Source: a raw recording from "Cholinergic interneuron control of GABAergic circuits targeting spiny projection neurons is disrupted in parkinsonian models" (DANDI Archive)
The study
The authors ask how striatal cholinergic interneurons, which release acetylcholine, control GABAergic interneurons that regulate spiny projection neurons, and compare healthy mice with Parkinson's disease models.

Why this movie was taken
It is one of many recordings, with repeated trials per field, made to compare electrically evoked acetylcholine release between control and model mice; it was not chosen for what it shows. This is a control male C57BL/6 mouse (mouse 1, slice 2, field 2, trial 3); the session label lists no drug. A 280 µm sagittal live slice of striatum was imaged by two-photon microscopy at 920 nm. GRAB-ACh3.0 is a membrane sensor that brightens when it binds extracellular acetylcholine. Left: fluorescence, fixed contrast. Right: dF/F against the 3 s before the pulse, black -20% to white +150%. The scanned disc is 50 µm across; the corners and central dot are unscanned. The clip runs 0 to 11.51 s (225 frames, about 0.05 s apart). A single electrical pulse is logged at 4.95 s, from a bipolar electrode outside the field. Smoothing over 3 frames and in space limits fine timing and detail; fine flicker is photon noise. Motion and bleaching are uncorrected. No structures are labelled.

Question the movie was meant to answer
Does sensor fluorescence change around a single electrical pulse in control striatum, and if so when, where and by how much?

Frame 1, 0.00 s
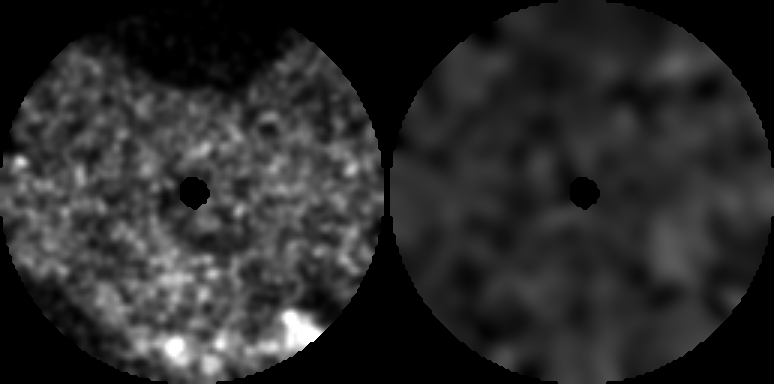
The membranes of this striatal neuropil carry GRAB-ACh3.0, so the tissue reports acetylcholine reaching the extracellular space around its fine processes. In striatum generally, cholinergic interneurons are only a small fraction of the neurons, but their dense axons fill the neuropil. Many keep firing spontaneously in slices, and acetylcholinesterase and diffusion quickly remove what they release (PMC8878708). The acetylcholine acts on nicotinic receptors, including those on some GABAergic interneurons, and on muscarinic receptors, including autoreceptors that restrain further release (PMC6587740).

The coming pulse should depolarise cholinergic axons directly, and perhaps recruit them through other inputs, testing how much this healthy network releases and how fast it is cleared.

For now the tissue is at rest, almost 5 s before stimulation. Sensor-bearing membrane forms a fine, dense mesh, probably packed dendrites, axons and perhaps glial processes. The large unlit region at one edge excludes sensor and could be a cell body, myelinated fibre bundle or vessel; the very bright clumps at the opposite edge may be strongly expressing cells or autofluorescent debris. The neuropil is about 8% above its reference level, evenly across the field and with weak mottling that photon noise can explain, so no local acetylcholine transient is evident. Because dF/F is measured against the 3 s before the pulse, steady tonic acetylcholine would be hidden in the baseline.

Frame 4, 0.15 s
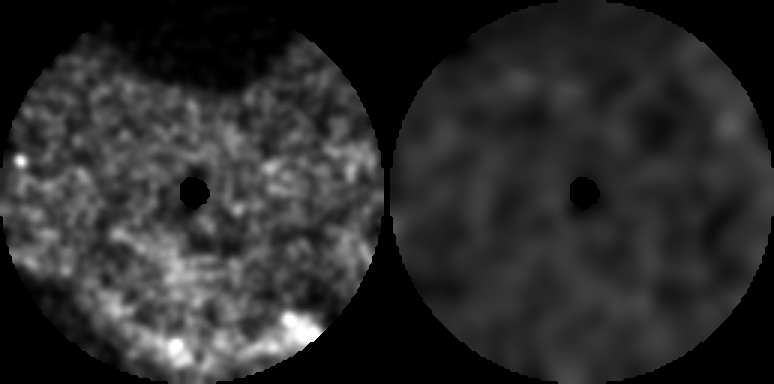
The cholinergic network shows no detectable release event over these 150 ms: GRAB-ACh3.0 stays near its resting level throughout the neuropil, and the faint dF/F patches shift or fade from one frame to the next without growing into a focus or spreading, as photon noise would.

That does not mean the cholinergic axons are silent. In other slice work, these interneurons typically fire spontaneously at a few spikes per second, so an interval this short may hold no spike or only one in any given axon. Unsynchronised release from scattered varicosities, quickly hydrolysed by acetylcholinesterase, would probably be too small and local to rise above this noise, or would add to a steady level already counted as baseline. What the quiet does show is that no large, synchronous acetylcholine wave swept the field here. The sensor-bearing mesh and the unlit region keep their arrangement, so the tissue appears stable.

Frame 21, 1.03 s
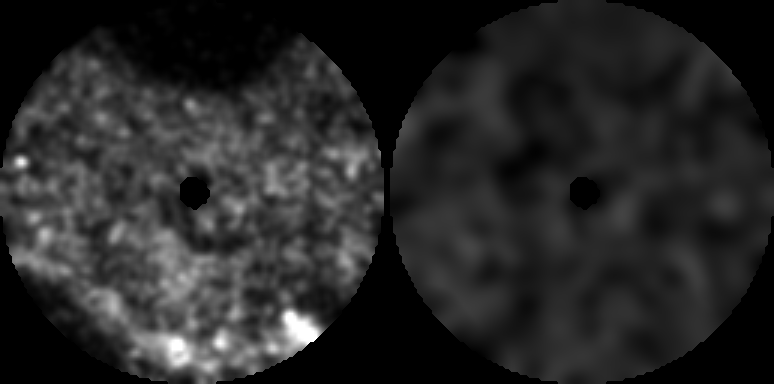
The striatal network stays at rest: over nearly a second, GRAB-ACh3.0 shows no acetylcholine transient, either across the neuropil or at a persistent focus. A brighter patch near the field edge at about 0.6 s fades without spreading, so I would not call it release.

This longer quiet says more than the first 150 ms did. At the firing rates typical of these interneurons in slices, 3-10 Hz (PMC8878708), many axons here would probably have fired at least once, so any spontaneous release was likely too sparse, too unsynchronised or too quickly removed to stand out.

The sensor does dim slowly, from about 8-9% above its reference to about 4%. The loss is smooth and similar everywhere, and other control recordings of this study begin with the same kind of decline, so bleaching of the sensor is likelier than a fall in tonic acetylcholine, though fluorescence alone cannot separate them.

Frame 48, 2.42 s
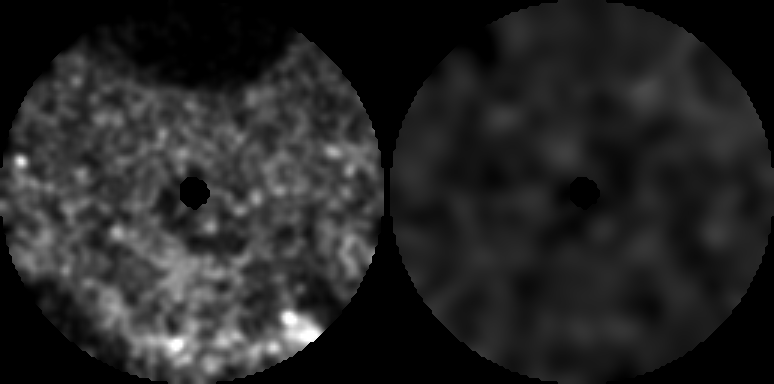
The striatal tissue remains at rest through another 1.4 s, with no acetylcholine transient: each faint patch of GRAB-ACh3.0 signal is replaced by others elsewhere within a few tenths of a second.

The sensor's own kinetics strengthen this reading. In other slices, GRAB-ACh3.0 responded to stimulation within about 0.1 s and took 0.9 s or more to fade (reported in PMC9363114), so a sizeable spontaneous burst should have left a lingering glow in one place. Whatever the cholinergic axons release here is therefore probably small or out of step between axons.

The slow dimming continues, from about 4% to about 1% above reference. It is gradual and shows no step or recovery, so it looks like continued bleaching and gives no sign of a shared pause in tonic release, though a small one could be lost within it.

From 1.95 s the tissue is inside its own reference window, so an average near zero is now partly built in; only brief departures from it would be informative.

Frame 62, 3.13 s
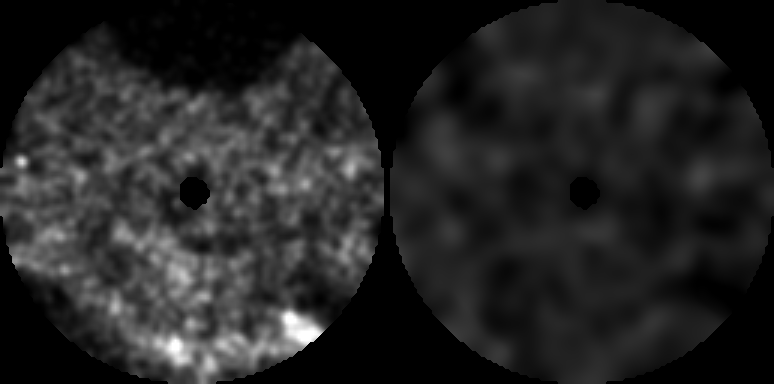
The striatal neuropil stays at rest for another 0.7 s, with no acetylcholine transient: GRAB-ACh3.0 holds near baseline, and its weak patches come and go at different places between frames. A slightly brighter spot at 3.13 s is no stronger than earlier flicker.

A flat trace does not mean silent axons. Many axons releasing out of step, with acetylcholinesterase and diffusion clearing each small pulse, could hold a steady ambient level that looks just as flat. What the movie argues against is a large synchronised release.

This calm probably matters for the coming test. Muscarinic autoreceptors on cholinergic terminals inhibit the calcium channels that drive release (PMC6587740), so an earlier burst could have weakened the evoked one. With no large burst seen in these 3 s, the terminals probably have not been depressed by one, although ongoing tonic release could still restrain them.

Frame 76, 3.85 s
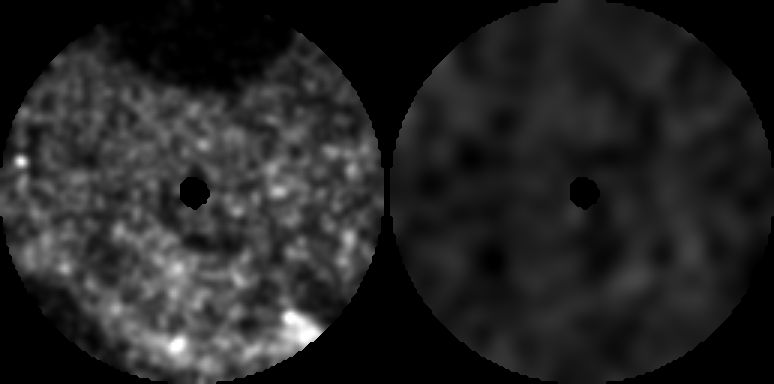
The striatal tissue did not visibly change over these 0.7 s: GRAB-ACh3.0 stays near baseline across the neuropil, and no patch grows, spreads or persists. The spot seen at 3.13 s is already gone about 0.1 s later. Sensor that had bound a real puff of acetylcholine should have faded more slowly than that, which supports reading the spot as noise.

With about 1.1 s left before the pulse, cholinergic axons here have produced no detectable synchronised release on their own. The sensor-bearing mesh, the unlit region and the bright clumps all keep their places, so tissue movement is not creating false signals.

A flat trace alone cannot show that the sensor is responsive. Low ambient acetylcholine, a steady tonic level or poorly responsive sensor would all look the same here; a rise after the pulse would rule out the last.

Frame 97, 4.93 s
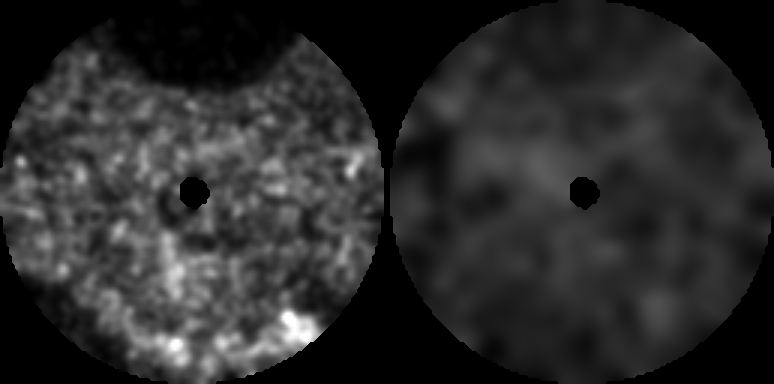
The striatal neuropil stays at rest through about 4.83 s, then starts to respond: by 4.93 s GRAB-ACh3.0 is about 10% above baseline on average across the field. This is wider and far more coherent than the earlier flicker.

The frame is labelled just before the 4.95 s pulse, but it may span the pulse, and three-frame smoothing mixes in the next frame, so the rise probably contains the first evoked signal rather than spontaneous release. If so, the pulse has depolarised many cholinergic axons almost together, and their varicosities are releasing acetylcholine faster than acetylcholinesterase and diffusion remove it.

The rise is strongest around the unscanned centre, about 17%, and weakest toward the margin, about 5%. That need not mean that release starts in the middle. The centre also leads the margin in other control fields of this study, including those of another mouse, so the order in which the laser scans the disc is the likelier cause than a spreading wave of transmitter.

A small tissue shift could change fine detail but would not brighten neuropil this broadly. Real acetylcholine binding should keep growing over the next 0.1 s or so; noise should not.

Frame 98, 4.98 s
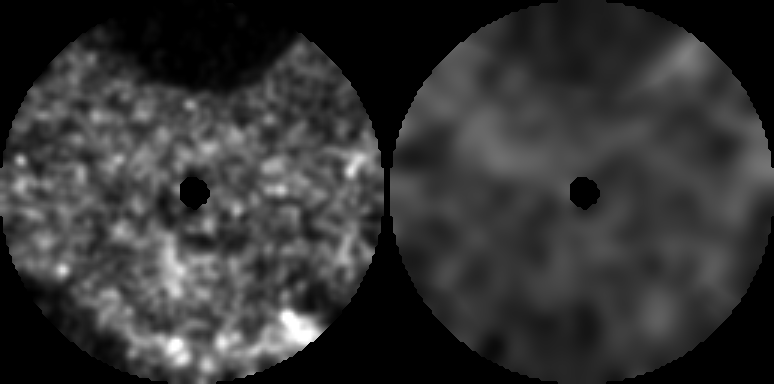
The pulse is now evoking acetylcholine release across the striatal neuropil. The faint rise has grown over the next 50 ms instead of fading, as real GRAB-ACh3.0 binding should. I read typical neuropil as roughly 20% above baseline, with stronger patches beside the unscanned centre and along the margin near the unlit region. The sensor-bearing mesh keeps its layout, which weakens the tissue-shift explanation and shows that the sensor is responsive.

The rise appears at several separated places almost together, without a front moving across the field. That fits an action potential invading many cholinergic axons nearly at once, opening calcium channels and driving vesicle release from scattered varicosities. Axons excited directly and those recruited by glutamatergic input would probably differ by only milliseconds, too little to separate here.

The patchiness may reflect varicosity or sensor density, but noise remains large at this level. Sensor kinetics and frame smoothing lag release itself, so the signal should still be climbing.

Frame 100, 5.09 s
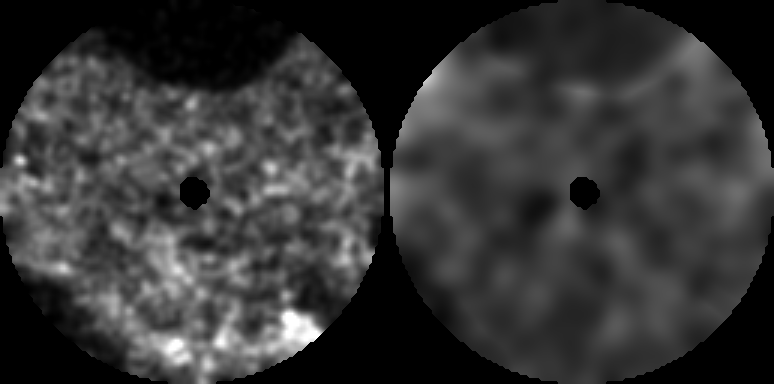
The acetylcholine signal reaches its peak and starts to fall within this interval. GRAB-ACh3.0 is highest at about 5.04 s, roughly 0.09 s after the pulse, when typical neuropil stands about 25% above its level just before the pulse; by 5.09 s it has slipped to about 23%. So the expected climb was real but lasted only one more frame. A single action potential probably released a brief, synchronous pulse of acetylcholine from many cholinergic varicosities, and free transmitter is already being removed while bound sensor outlasts it.

Small patches rearrange, and the one beside the unscanned centre fades within about 0.1 s, so I would not treat it as a release hotspot. On a broader scale the response is uneven: neuropil on one side of the field, between the margin and the centre, stays 7-13 percentage points above the rest, which may reflect denser varicosities or more responsive sensor.

A thin bright rim now lines the unlit region, near 30% where the adjoining neuropil is near 18%. It could be responding membrane. The image has also moved by roughly 0.1 µm toward the unlit region, which would brighten this border only modestly, so a shift alone explains it poorly. The unlit interior stays much closer to baseline than the neuropil, which argues against a uniform brightness offset.

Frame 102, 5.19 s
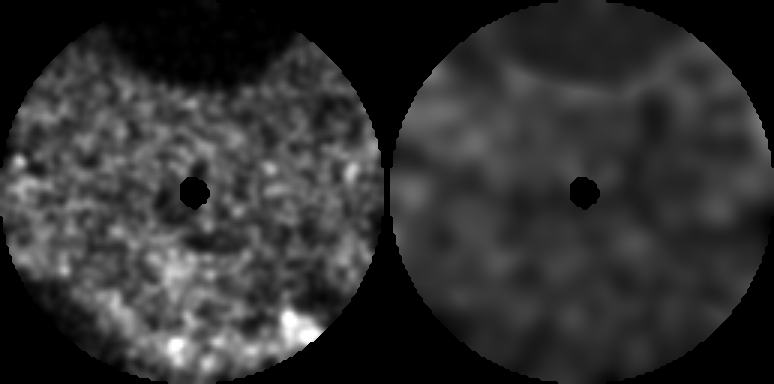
The acetylcholine signal is past its peak and falling, about 0.24 s after the pulse. GRAB-ACh3.0 is still raised across much of the neuropil at 5.19 s, but typical tissue has dropped steadily from about 21% to about 15% above baseline over the last 0.1 s.

This steady fall fits a brief release from cholinergic varicosities that has largely ended. Acetylcholinesterase and diffusion have probably removed much of the free transmitter, while sensor unbinding slows the visible fade; continued release balancing clearance would hold the signal flat.

The patch at the outer edge weakens, so it was probably partly noise or border smoothing. The neuropil between that edge and the centre stays about 12 percentage points brighter than elsewhere, as it has since the onset, possibly reflecting more varicosities or sensor. The rim along the unlit region holds near 30% while neighbouring neuropil fades, so it lags the main response; delayed acetylcholine at this border and a slight shift both remain possible.

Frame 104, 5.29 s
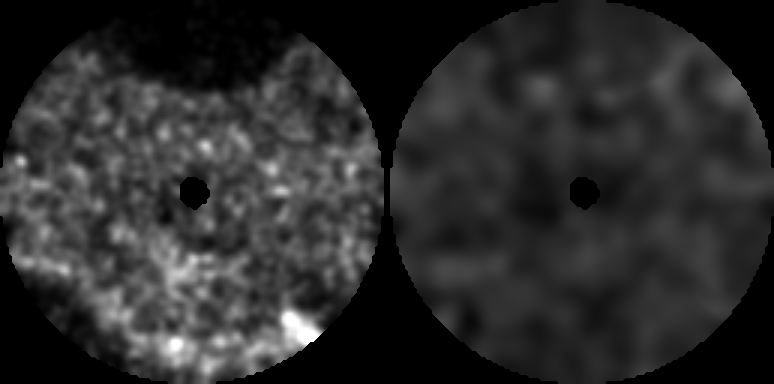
The acetylcholine signal keeps declining, about 0.34 s after the pulse. GRAB-ACh3.0 fades across most of the neuropil, with typical tissue near 9% above baseline at 5.29 s, against 15% at 5.19 s, and places beside the unscanned centre close to baseline. This continued fall weakens the idea that release is balancing clearance.

Cholinergic varicosities have probably stopped synchronous release, and acetylcholinesterase and diffusion are clearing the transmitter faster than any residual release replaces it. In other striatal slices, inhibiting acetylcholinesterase prolongs the GRAB-ACh3.0 signal without raising the single-pulse peak (PMC13449880), which supports the enzyme's part in such a fade. Because sensor unbinding slows the visible decline, free acetylcholine has probably fallen further than the signal suggests. Such a short pulse would suit fast nicotinic signalling to GABAergic interneurons, though their response is not seen here.

The neuropil between the outer edge and the centre, 8 to 13 points brighter than elsewhere up to 5.24 s, now loses that excess. It was several times the usual fluctuation there, so a stronger local response is plausible, but one trial cannot establish it. The rim along the unlit region is dimmer but still stands out, near 21% against about 9% in the tissue beside it.

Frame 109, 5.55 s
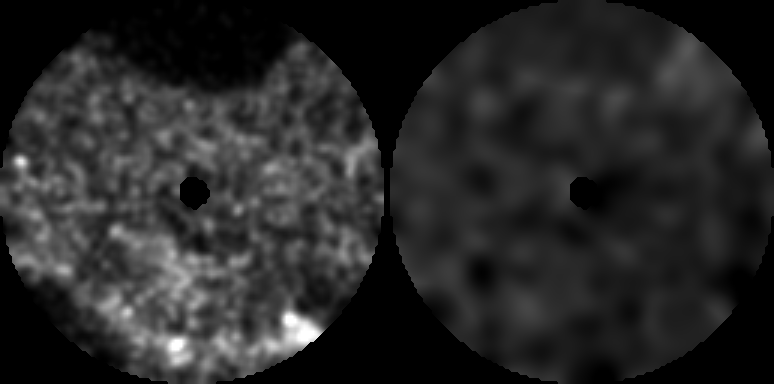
The striatal neuropil has cleared most of the evoked acetylcholine, 0.6 s after the pulse. GRAB-ACh3.0 fades across most of the field, with typical tissue falling from about 11% to about 5% above its level just before the pulse, and many places at baseline. No second rise is seen, so cholinergic axons show no synchronous rebound.

The signal has halved about every 0.23 s since its peak. That is faster than the sensor fades in other published slice work, 0.9 s or longer after stimulation (reported in PMC9363114). In two other control recordings of this study, from one field in another mouse, it halves in only 0.12-0.14 s. If the sensor behaves alike in both, unbinding alone does not set the pace here, and free acetylcholine probably lingers somewhat longer in this field, through slower clearance or more drawn-out release. The fade still gives only an upper limit on how long free acetylcholine lasts.

Patches dipping below baseline shift between frames, so they do not show a pause in tonic release. Neuropil near the margin beside the unlit region stays brighter through 5.55 s, but whether this is lingering acetylcholine or edge noise is unclear. The rim remains visible at 5.34-5.40 s and weakens by 5.5 s, later than the surrounding neuropil, which leaves its cause open.

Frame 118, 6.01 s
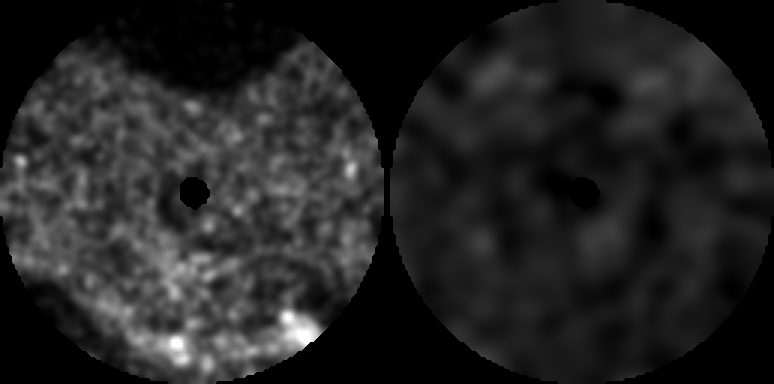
The striatal neuropil has returned to rest by about 5.96-6.01 s, about 1 s after the pulse. GRAB-ACh3.0 loses its last roughly 5% over this half-second, with a slow tail that barely changes from 5.60 to 5.81 s and then falls to the level seen just before the pulse.

Acetylcholinesterase and diffusion have therefore probably returned free acetylcholine close to its pre-pulse level. The return also means no measurable build-up of ambient transmitter and no delayed second release. Cholinergic axons may still be firing out of step, and their terminals may still be depressed by muscarinic autoreceptors; without a second pulse, this recording cannot show either.

The neuropil now sits about 2% below its reference, but so it did just before the pulse, because the sensor dims slowly through the recording. In other work, even one cholinergic interneuron spike can briefly pause its neighbours (PMC7547109), yet a pause here could not be separated from noise and this slow dimming. The brightness near the margin beside the unlit region fades and returns, so edge noise or a slight shift now seems likelier than lingering acetylcholine.

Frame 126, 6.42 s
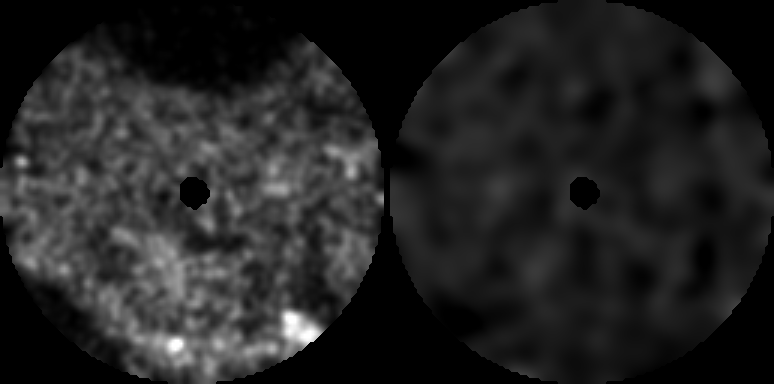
The striatal tissue stays at rest from 6.01 to 6.42 s, about 1.1 to 1.5 s after the pulse. GRAB-ACh3.0 flickers around its pre-pulse level across the neuropil, with no second acetylcholine rise and no lasting field-wide dip. A weak patch beside the unscanned centre persists for about 0.1 s around 6.2 s, then disappears without spreading, so I would not call it release.

In other work, synchronous cholinergic firing can recruit GABAergic interneurons through nicotinic receptors, and these inhibit the cholinergic cells in turn; a pause can then end in rebound firing. No synchronous rebound large enough to detect appears here. That does not show the circuit is inactive, because one pulse may recruit it weakly and unsynchronised spikes would be lost in the noise.

Neuropil beside the unlit region has lost its extra brightness by 6.17 s, further weakening the idea that acetylcholine lingered there.

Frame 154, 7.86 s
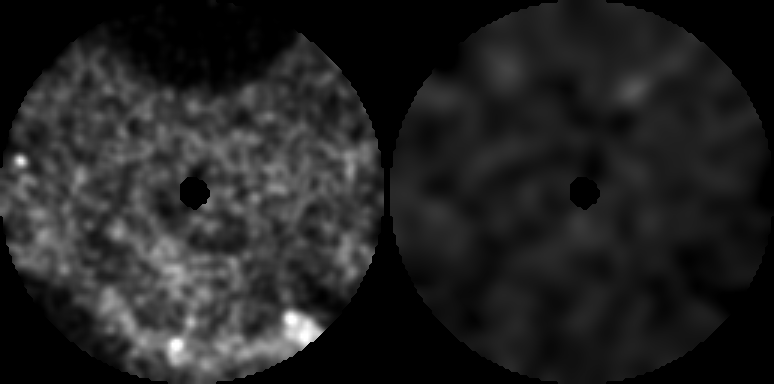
The striatal tissue stays at rest from 6.42 to 7.86 s, about 1.5 to 2.9 s after the pulse. GRAB-ACh3.0 shows no acetylcholine transient across the neuropil, and patches appear in different places without growing or spreading. The margin beside the unlit region brightens again near 6.5 s with no stimulus, which favours edge noise for its earlier flickers. A brighter spot beside the unlit region at 7.86 s is absent at 7.60 s and resembles earlier flicker, so I would not call it release unless it persists.

Slower feedback could act in this window. In other work, dopamine released in striatal slices acts through D2 receptors to pause cholinergic interneurons (PMC6175576). The sensor does decline slightly here, from about 2% to about 3% below its reference, but this continues the smooth dimming present since the start of the recording, so bleaching explains it better than a late fall in tonic acetylcholine. Any D2-mediated slowing is therefore weak here, or hidden because ambient acetylcholine contributes little to the baseline. The evoked fall just after the pulse was many times faster than this drift, so it still reflects loss of bound acetylcholine.

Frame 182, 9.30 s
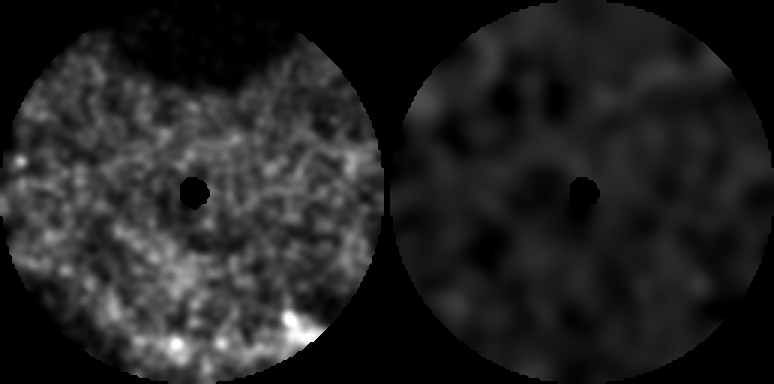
The striatal tissue shows no new response from 7.86 to 9.30 s, about 2.9 to 4.4 s after the pulse. Apart from its slow dimming, which leaves it roughly 2% below its level just before the pulse, GRAB-ACh3.0 stays flat across the neuropil, and its bright and dark patches rearrange without growing or spreading. One pulse therefore produced one detectable acetylcholine transient, with no late wave large enough to see.

The spot beside the unlit region, which I said to watch, is weaker and slightly displaced at 8.12 s, lost in the flicker at 8.32 s, and only faintly suggested nearby at 8.58 s. Repeated local release is possible, but noise or tiny shifts at this dim margin are likelier, because low baseline fluorescence exaggerates dF/F.

Within this quiet, cholinergic terminals may still be recovering their releasable vesicles and shedding autoreceptor inhibition. A baseline sensor reading does not show that release capacity has recovered; a second pulse would be needed.

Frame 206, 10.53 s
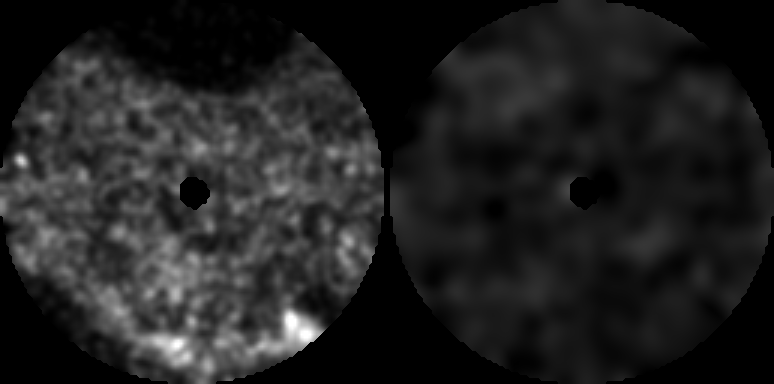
The striatal tissue shows no new response from 9.30 to 10.53 s, about 4.4 to 5.6 s after the pulse: GRAB-ACh3.0 continues only its slow dimming, now about 3% below its level just before the pulse, and no acetylcholine transient builds across the neuropil. A small spot beside the unscanned centre at 10.12 s is gone by 10.33 s. Another, slightly displaced, appears at 10.53 s opposite a dark patch. Bound sensor should have kept some of its glow over 0.2 s, so noise or a tiny shift at this border is likelier than repeated release from a varicosity.

The long quiet puts the evoked response in scale. In cultured cells, saturating acetylcholine raises this sensor's fluorescence severalfold, so a rise of about 25% probably left most of the sensor unbound, unless tonic acetylcholine already occupied much of it. If so, the sensor has room to report larger release. Three other control recordings of this study, from two other fields, do rise further, to nearly 60%, so response size varies widely between control fields and one field cannot stand for healthy striatum.

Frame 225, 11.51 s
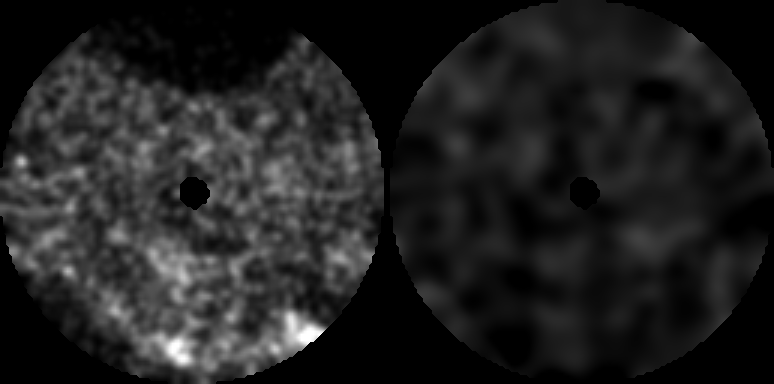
The striatal tissue stays at rest to the end of the clip, about 6.6 s after the pulse: GRAB-ACh3.0 keeps its slow dimming, ending about 3% below its level just before the pulse, and no acetylcholine transient forms. The spot beside the unscanned centre is absent at 10.69 s, returns at 10.84 s and gives way to a dark patch by 11.00 s, reversing too quickly for sensor unbinding, so noise or a tiny shift at that border remains likelier than release.

Over the whole trial, one pulse evoked one brief, field-wide rise that peaked about 25% above the pre-pulse level roughly 0.09 s after the pulse, halved about 0.23 s later and was gone by about 1 s. The rise was uneven, stronger on one side of the neuropil, but no small hotspot was reliable. Near-synchronous release from many cholinergic varicosities, followed by rapid clearance, explains this best. The parts played by acetylcholinesterase and diffusion are inferred from other work, and the movie does not separate directly excited axons from those recruited through other inputs. Blocking the enzyme or glutamate receptors would test these points.

